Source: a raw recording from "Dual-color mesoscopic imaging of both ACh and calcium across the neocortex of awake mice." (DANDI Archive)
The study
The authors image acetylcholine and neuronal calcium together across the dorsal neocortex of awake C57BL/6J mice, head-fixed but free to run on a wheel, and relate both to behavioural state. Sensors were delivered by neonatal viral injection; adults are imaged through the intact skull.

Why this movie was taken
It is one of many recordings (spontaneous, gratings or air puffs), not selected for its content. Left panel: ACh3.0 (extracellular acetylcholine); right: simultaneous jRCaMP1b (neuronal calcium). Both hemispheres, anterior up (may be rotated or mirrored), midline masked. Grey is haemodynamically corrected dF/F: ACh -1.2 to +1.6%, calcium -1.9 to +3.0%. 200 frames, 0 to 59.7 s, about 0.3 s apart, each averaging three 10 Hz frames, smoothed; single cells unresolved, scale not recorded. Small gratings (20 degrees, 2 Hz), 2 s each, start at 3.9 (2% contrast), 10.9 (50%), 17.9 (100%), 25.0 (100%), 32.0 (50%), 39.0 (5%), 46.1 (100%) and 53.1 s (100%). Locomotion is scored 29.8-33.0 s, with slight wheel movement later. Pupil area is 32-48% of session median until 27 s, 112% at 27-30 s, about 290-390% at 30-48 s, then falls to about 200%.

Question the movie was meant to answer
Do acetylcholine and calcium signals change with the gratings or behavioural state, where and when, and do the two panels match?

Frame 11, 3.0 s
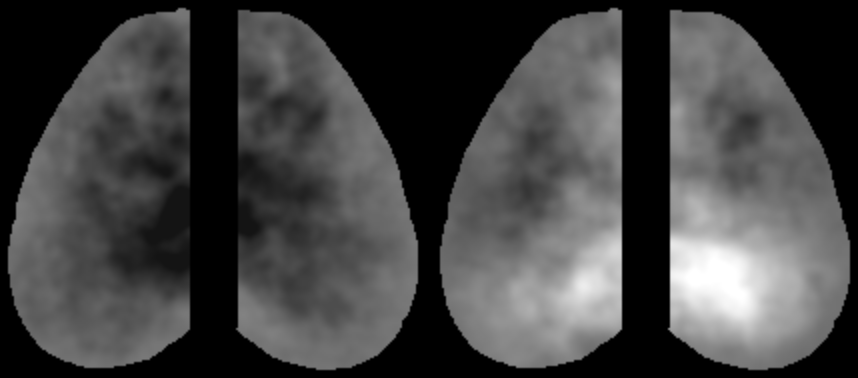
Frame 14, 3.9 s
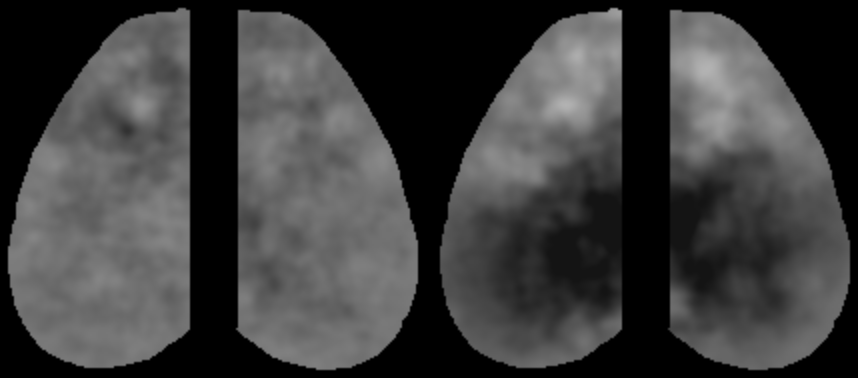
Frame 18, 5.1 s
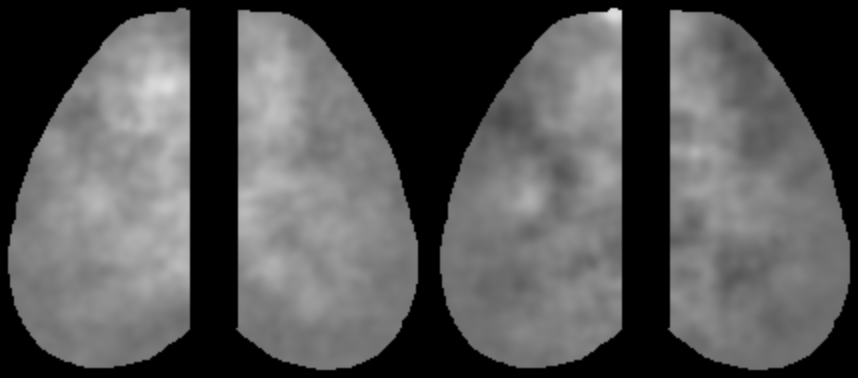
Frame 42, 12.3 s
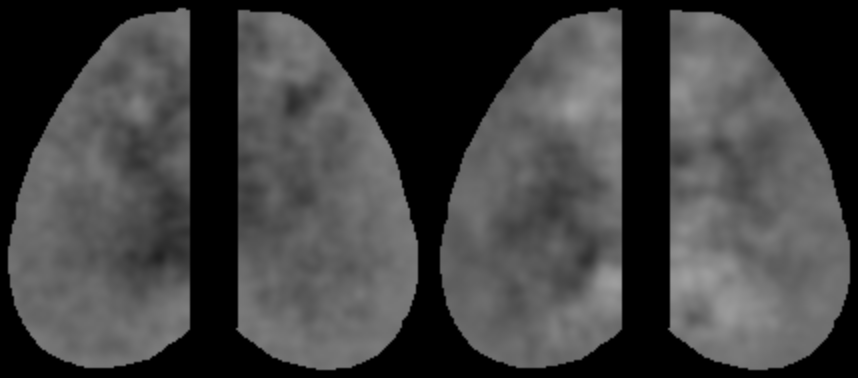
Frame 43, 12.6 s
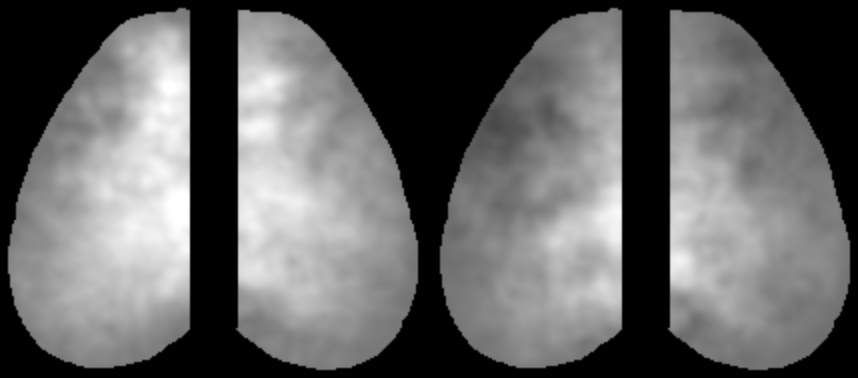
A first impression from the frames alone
The strongest posterior calcium bursts occur inside the two deepest acetylcholine troughs. Seen in frames: acetylcholine reaches the display floor medially in two episodes (about 2.7-3.3 s and 24.3-25.5 s). Posterior calcium bursts at 3.0 s and again at 24.3 and 24.9 s, brightest in the same hemisphere each time. The trough lies more anterior than the burst, so simple bleed-through between channels does not explain the pairing. Established knowledge: low acetylcholine favours offline network states, including hippocampal sharp-wave ripples, and retrosplenial cortex is closely coupled to hippocampus. Inference: a brief cholinergic withdrawal may release posterior cortex into a ripple-linked or similar offline burst. Against it: the 10.5 s burst in the same hemisphere was not reported within a deep trough, and the abrupt trough edges could be optical.

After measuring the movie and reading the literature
Calcium bursts in acetylcholine troughs: real, possibly chance
In a quiet, small-pupilled mouse, three bursts of activity at the back of the cortex fell where the acetylcholine signal was lowest, but across six recordings from three mice only 5 of 51 such bursts did so, no more than chance, and most came with a rise in acetylcholine.

The test that matters most came out against the claim: of 51 quiet posterior calcium bursts in six movies from three mice, 5 fell in the lowest tenth of acetylcholine, where 5.2 were expected. The pairing seen by the first reader is real in the frames but is not shown to be more than coincidence.

What is seen: medial ACh fell to about -0.9% at 2.4-3.3 s and to -0.7 to -1.0% at 24.0-25.5 s, the only deep runs of this clip's small-pupil period. Posterior calcium peaked inside them at 3.0, 24.3 and 24.9 s, 3 of 11 bursts in that period. They are not simply the strongest: a 1.48% burst at 1.8 s came before the trough, and the clip maximum came later, with arousal and high ACh. Calcium also dropped sharply in and beside the troughs. In a second mouse, AM05, 2 of 17 bursts occurred at low ACh; four further movies had none of 23.

The usual relation is the opposite of the proposed one. Over 49 bursts ACh rises, by 1.6 SD, and is above its median in 80%. Asking by episode whether troughs contain bursts gave 3 of 3 at one setting and 2 of 4 at another, with no p below 0.11. Right-sided dominance holds for all three trough bursts but also for 6 of 11 bursts, and appears at 22.8 s without a detected burst.

The best reading is a shared low-arousal state, held at about 45%. The deepest ACh lies in the smallest or second-smallest pupil bin in three of six movies, but not in the other three; pupil size tracks ACh depth significantly in only one. Chance is the main rival. An optical or motion residue in the troughs stays open, because the 395 nm channel and a motion trace are not available; the trough map itself is unchanged by the bursts (r=0.98), which excludes crosstalk.

Cause and mechanism are untested. Ripple linkage has no direct evidence here; awake ripple studies report retrosplenial voltage deactivation but glutamate activation (PMC9876570). The clip is a selected, averaged, smoothed and clipped excerpt, so fast timing and true depth are uncertain.

The nearest opened paper, PMC13251989, already shows cortical ACh following pupil-linked arousal. Only the low-ACh bursts would be new. The source paper could not be opened (a check gives a summary). Complete recordings with the 395 nm channel, split by pupil size, would settle it.

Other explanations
1. CHANCE OVERLAP, about 30%. For: 5 of 51 versus 5.2 expected; no episode-level test is significant (p=0.12-0.42). Against: bursts usually accompany ACh rises, so bursts at the ACh minimum are out of character; main alone 3 of 11 versus 1.1 (p=0.09). Few episodes, so low power.

2. OPTICAL OR HAEMODYNAMIC RESIDUE in the troughs, about 18%. For: midline-centred maps, abrupt edges, an ACh fall after the 1.8 s burst; the 395 nm channel and a motion trace are not in the movie, so the deciding test could not be run. Against: recovery within one 0.3 s frame (-1.00 to +0.01; -0.93 to -0.21) is too quick for blood flow (inference) but not for motion; four larger or similar ACh-coupled AM05 bursts were followed by no such fall within 0.9 s; no raised spatial residual.

3. CHOLINERGIC WITHDRAWAL RELEASES A RIPPLE-LINKED BURST (first reader), under 5%. For: ACh falls 0.3-0.9 s before the 3.0 and 24.3 s bursts. Against: over 49 bursts ACh rises, mean z=+1.62, above median in 80%. Untested: no hippocampal recording.

4. GRATING RESPONSE, under 5%. Two of three bursts precede their grating; the grating-triggered mean shows no consistent response. The 24.9 s frame is not fully excluded.

5. CHANNEL CROSSTALK, under 2%. The trough persists through calcium highs and lows (r=0.98). The reader's spatial argument is insufficient: trough and burst maps are unrelated in main (r=-0.10) but overlap with opposite sign in AM05 (r=-0.75).

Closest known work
Nearest opened: PMC13251989 (passages). Cortical ACh sensor in awake head-fixed mice fluctuates at 0.1-1 Hz coherently with pupil and face movement. Same: cortical ACh follows arousal, so low ACh with a small pupil is expected. Differs: fibre photometry, no calcium map. Left as new: only the occurrence of posterior calcium bursts at the ACh minimum (5 of 51), not above chance.

PMC9876570 (passages): awake wide-field voltage and glutamate around hippocampal ripples. Voltage deactivation is strongest in agranular retrosplenial cortex, while glutamate shows activation. So voltage does not favour the ripple reading and glutamate does not exclude it. No ACh result in the passages returned.

PMC7096182 (passages): largest ripple-related modulation in retrosplenial cortex in sleep; unilateral imaging; no ACh measurement in the passages returned.

PMC7181800 (opened, a check, no match for acetylcholine or calcium imaging; abstract): ripple coupling to granular retrosplenial cortex in awake head-fixed mice, by electrophysiology.

PMC8064750 and PMC6435325 (abstracts only; not opened): septal cholinergic activation reduces ripples; hippocampal calcium and cholinergic state. Different structure.

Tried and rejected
Came out against a trough-burst link:
- Burst counts in lowest ACh: 3 of 51 in the lowest 5% (expected 2.7, p=0.52); 5 of 51 in the lowest 10% (expected 5.2, p=0.62).
- Trough episodes with a burst at six threshold and gap settings: p=0.12-0.42.
- Burst-triggered ACh is raised, p<=0.03 in five of six movies and 0.07 in 125: the measure can find a relation, and it is the opposite one. Same at prominence 0.5, 0.8, 1.2%.
- Low-ACh calcium variability raised significantly in one of six movies.
- Pupil against ACh depth: significant in one of six.

Other checks: no consistent grating-triggered response; motion proxy not raised, but weak; no repeated frames, smallest mean difference 7.1 grey levels.

Could not be run: 395 nm channel, motion trace, mutant sensor, EEG or hippocampal recording, full-length recording.

Processing: the movie is a selected 60 s excerpt, three 10 Hz frames averaged, median-filtered, smoothed and clipped. These steps can blur sub-0.3 s timing, hide motion, cut trough depth and sharpen apparent trough edges. They do not by themselves create opposite changes in the two panels, but haemodynamic correction and dF/F baselining upstream could bias trough depth. Thresholds and quiet windows were chosen after seeing the traces, without multiple-test correction. Pooled burst numbers differ (51 or 49) with how edges are handled.

